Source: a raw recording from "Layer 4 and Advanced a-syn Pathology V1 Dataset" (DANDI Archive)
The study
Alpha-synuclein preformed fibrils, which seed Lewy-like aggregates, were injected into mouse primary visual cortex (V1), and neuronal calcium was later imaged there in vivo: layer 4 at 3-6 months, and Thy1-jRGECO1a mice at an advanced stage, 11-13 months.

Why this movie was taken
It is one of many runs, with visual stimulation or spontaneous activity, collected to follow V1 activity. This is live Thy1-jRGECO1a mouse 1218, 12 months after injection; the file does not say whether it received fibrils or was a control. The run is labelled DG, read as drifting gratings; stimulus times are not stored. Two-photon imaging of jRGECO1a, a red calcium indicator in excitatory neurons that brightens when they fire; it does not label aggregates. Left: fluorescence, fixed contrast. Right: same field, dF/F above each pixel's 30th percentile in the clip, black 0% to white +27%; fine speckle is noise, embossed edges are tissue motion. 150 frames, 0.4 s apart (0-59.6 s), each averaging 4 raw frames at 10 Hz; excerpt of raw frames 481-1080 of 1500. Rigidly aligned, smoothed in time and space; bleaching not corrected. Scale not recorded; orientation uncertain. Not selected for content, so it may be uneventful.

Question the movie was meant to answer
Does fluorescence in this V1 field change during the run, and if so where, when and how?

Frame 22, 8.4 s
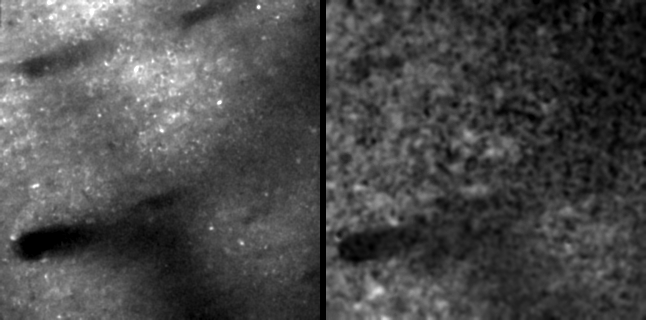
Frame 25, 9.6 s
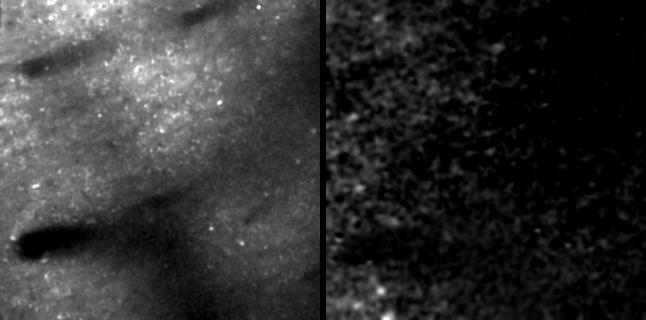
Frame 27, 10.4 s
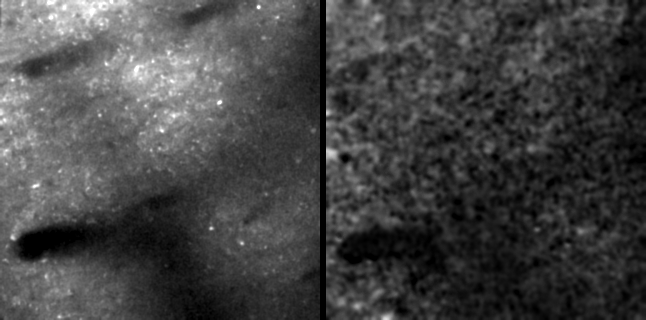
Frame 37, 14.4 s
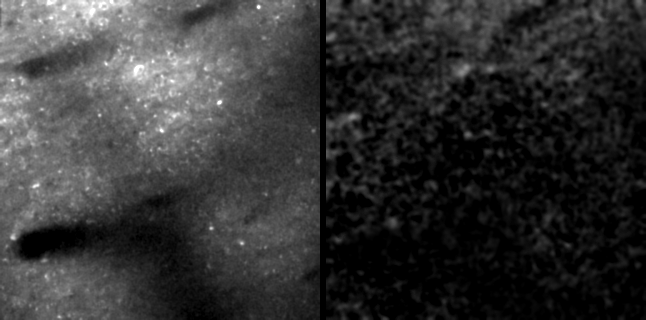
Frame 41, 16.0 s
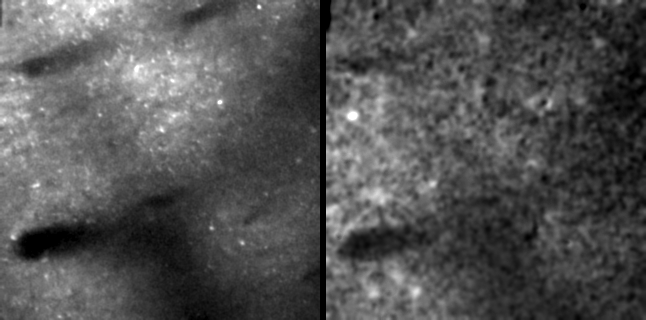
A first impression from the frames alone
A ring-shaped soma is active between the main group's bursts and falls below baseline during the largest shared episode. A source at this soma is bright or faintly above its surroundings at 6.8, 14.4, 23.6, 30.4, 34.0, 47.6, 50.8 and 59.6 s, mostly in the half of the approximately 4 s cycle when the central and upper-right cells are quiet. At 16.0-17.6 s, when those cells fire and neuropil peaks, a compact dark spot sits at the same place. The dark spot remains at 17.2 and 17.6 s, after the soma sharpened and the alignment gap closed. Inference: the cell could prefer another phase or direction of the stimulus and be suppressed, for example by local inhibition, when the rest is driven. Defocus explains 16.0-16.8 s equally well, and the small sample of displayed frames could flatter the phase relation.

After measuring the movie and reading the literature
One V1 neuron fires apart from its neighbours
In one minute of mouse visual cortex imaging, 6 of 7 flashes of a ring-shaped neuron fell between its neighbours' rhythmic bursts, but a second recording of the same cell gave 3 of 8, and its dark dip is mostly explained by the cell not joining the surrounding glow, so suppression is not shown.

Two of the tests asked for cannot be run: the movie holds no unsmoothed 10 Hz data and no grating times. The one repeat went against the finding.

A bright ring-shaped neuron in V1 of mouse 1218 does brighten near 7, 14, 24, 31, 34, 48 and 50-52 s. Top and bottom of the ring rise together (r=0.83), so these look like real calcium events. Its upper-right neighbour follows a steady 4 s rhythm, presumably the gratings (13 peaks, R=0.95). With a neuropil coefficient of 0.6, as published for V1, 6 of 7 ring transients fall more than 1 s from the burst phase; chance is about half. The ring is not significantly locked to the rhythm.

The opposition is fragile. Correlation with the upper-right cell is -0.29 (p=0.015) at coefficient 0.6, -0.37 at 1, but -0.09 without subtraction; with the central cell it is -0.13 (p=0.19) at 0.6. Seventeen of 400 bright sites are as opposed. Clip 587 shows the same cell at the field edge: there the correlation is +0.16 at 0.6 and 3 of 8 transients are off-burst. Cropping the main clip at that row does not alter its result, so the edge is not the reason. Every movie has some opposed ROIs, most of all a spontaneous run (11 of 40).

The dark spot at 16.0-17.6 s is visible and unusual: 3 of 400 sites dip as far below their surroundings. For the soma as a whole it is not a fall below baseline. Unsubtracted, the soma stays above its 30th percentile until 17.6 s; with 0.6 it returns to its earlier low level, although a small upper-arc patch goes 4% lower. The soma was also losing its 14 s transient. Displacement and sharpness explain about half the dip on the right arc and in the spot, but little on the left, and puncta and shift-matched frames do not show it.

Averaging of four frames, 1-2-1 smoothing, the percentile baseline and sub-pixel alignment can shape the spot and blur its timing; they would not create the transients. Taking 60 of 150 s could have flattered the phase relation.

Seen: one cell's transients, and a soma darker than bright neuropil. Inferred: an independently active or differently tuned neuron (about 80%). Untested: tuning, inhibition (about 8%), any alpha-synuclein link. Cells inactivated while a grating ensemble fires are already known in mouse V1 (PMC11015011). No source paper was found.

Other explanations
1. Active suppression when the group fires ('offsemble' cell), about 8%. For: dips at 41.2 s (-5.8%) and 48.8 s (-5.0%), mean -2.75% over 11 peaks, p=0.007; r=-0.29, p=0.015 at coefficient 0.6; ring-quiet frames r=-0.44, though coefficient 1 biases it negative. Against: +0.4% at 52.8 s; absent without subtraction; absent in 587.
2. Motion/defocus alone, about 7%. For: sharpness 0.0359 to 0.0282 at frames 39-42 (partly expected from the rising background). Against: left arc, puncta and shift-matched frames. It cannot explain the transients, which share the ring's shape (top-bottom r=0.83).
3. Offset or second-phase response, about 5%. For: 6 of 7 transients off-burst in the main clip. Against: 3 of 8 in 587; locking not significant.
4. Alpha-synuclein effect: untestable, treatment not recorded.

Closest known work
Nearest: PMC11015011 (opened). Mouse V1 layer 2/3, drifting gratings, 12 mice: 'offsemble' neurons (about 20-26% of cells) are inactivated while an ensemble fires and their calcium decays faster. Same: a cell quiet while a co-active group fires. Differs: hundreds of cells, known stimulus, volumetric imaging; their signal is (ROI - neuropil)/neuropil. Nothing is left as new here beyond one unreplicated cell.
PMC10774145 (opened): photostimulated ensembles suppress or activate neighbours by distance and tuning, checked over neuropil coefficients 0-1. Causal; here there is none.
PMC5519560 (opened): grating-driven neuropil strongly modulated and more reliable than somata, contamination scale 0.6. Explains a dark soma in bright neuropil; does not describe this case in the passages read.
PMC6181368 (opened): Thy1-jRGECO1a V1 gratings, neuropil factor 0.7, half-decay 110-180 ms; only increases were classed as responses.
PMC8643497 (opened): cortical calcium imaging after striatal alpha-synuclein seeding; passages read do not concern anticorrelated cells.
PMC11002944, PMC8815790, PMC8655498 (opened): background only.

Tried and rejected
Saturation as sole cause (up to 47 saturated pixels in the box): rejected, unsaturated pixels and right panel agree. Motion as sole cause: rejected by puncta, left arc and shift-matched frames. Frame edge as reason for non-replication in 587: rejected. 4 s locking of the ring: not supported. Direction order from the 16.4 s autocorrelation (0.34): too weak. Grating-specific opposition: rejected, 11 of 40 ROIs in the spontaneous run. Not runnable: unsmoothed 10 Hz data, alignment to grating direction, the 900 raw frames outside the clip. Checks and part of a check ended in errors and were redone.

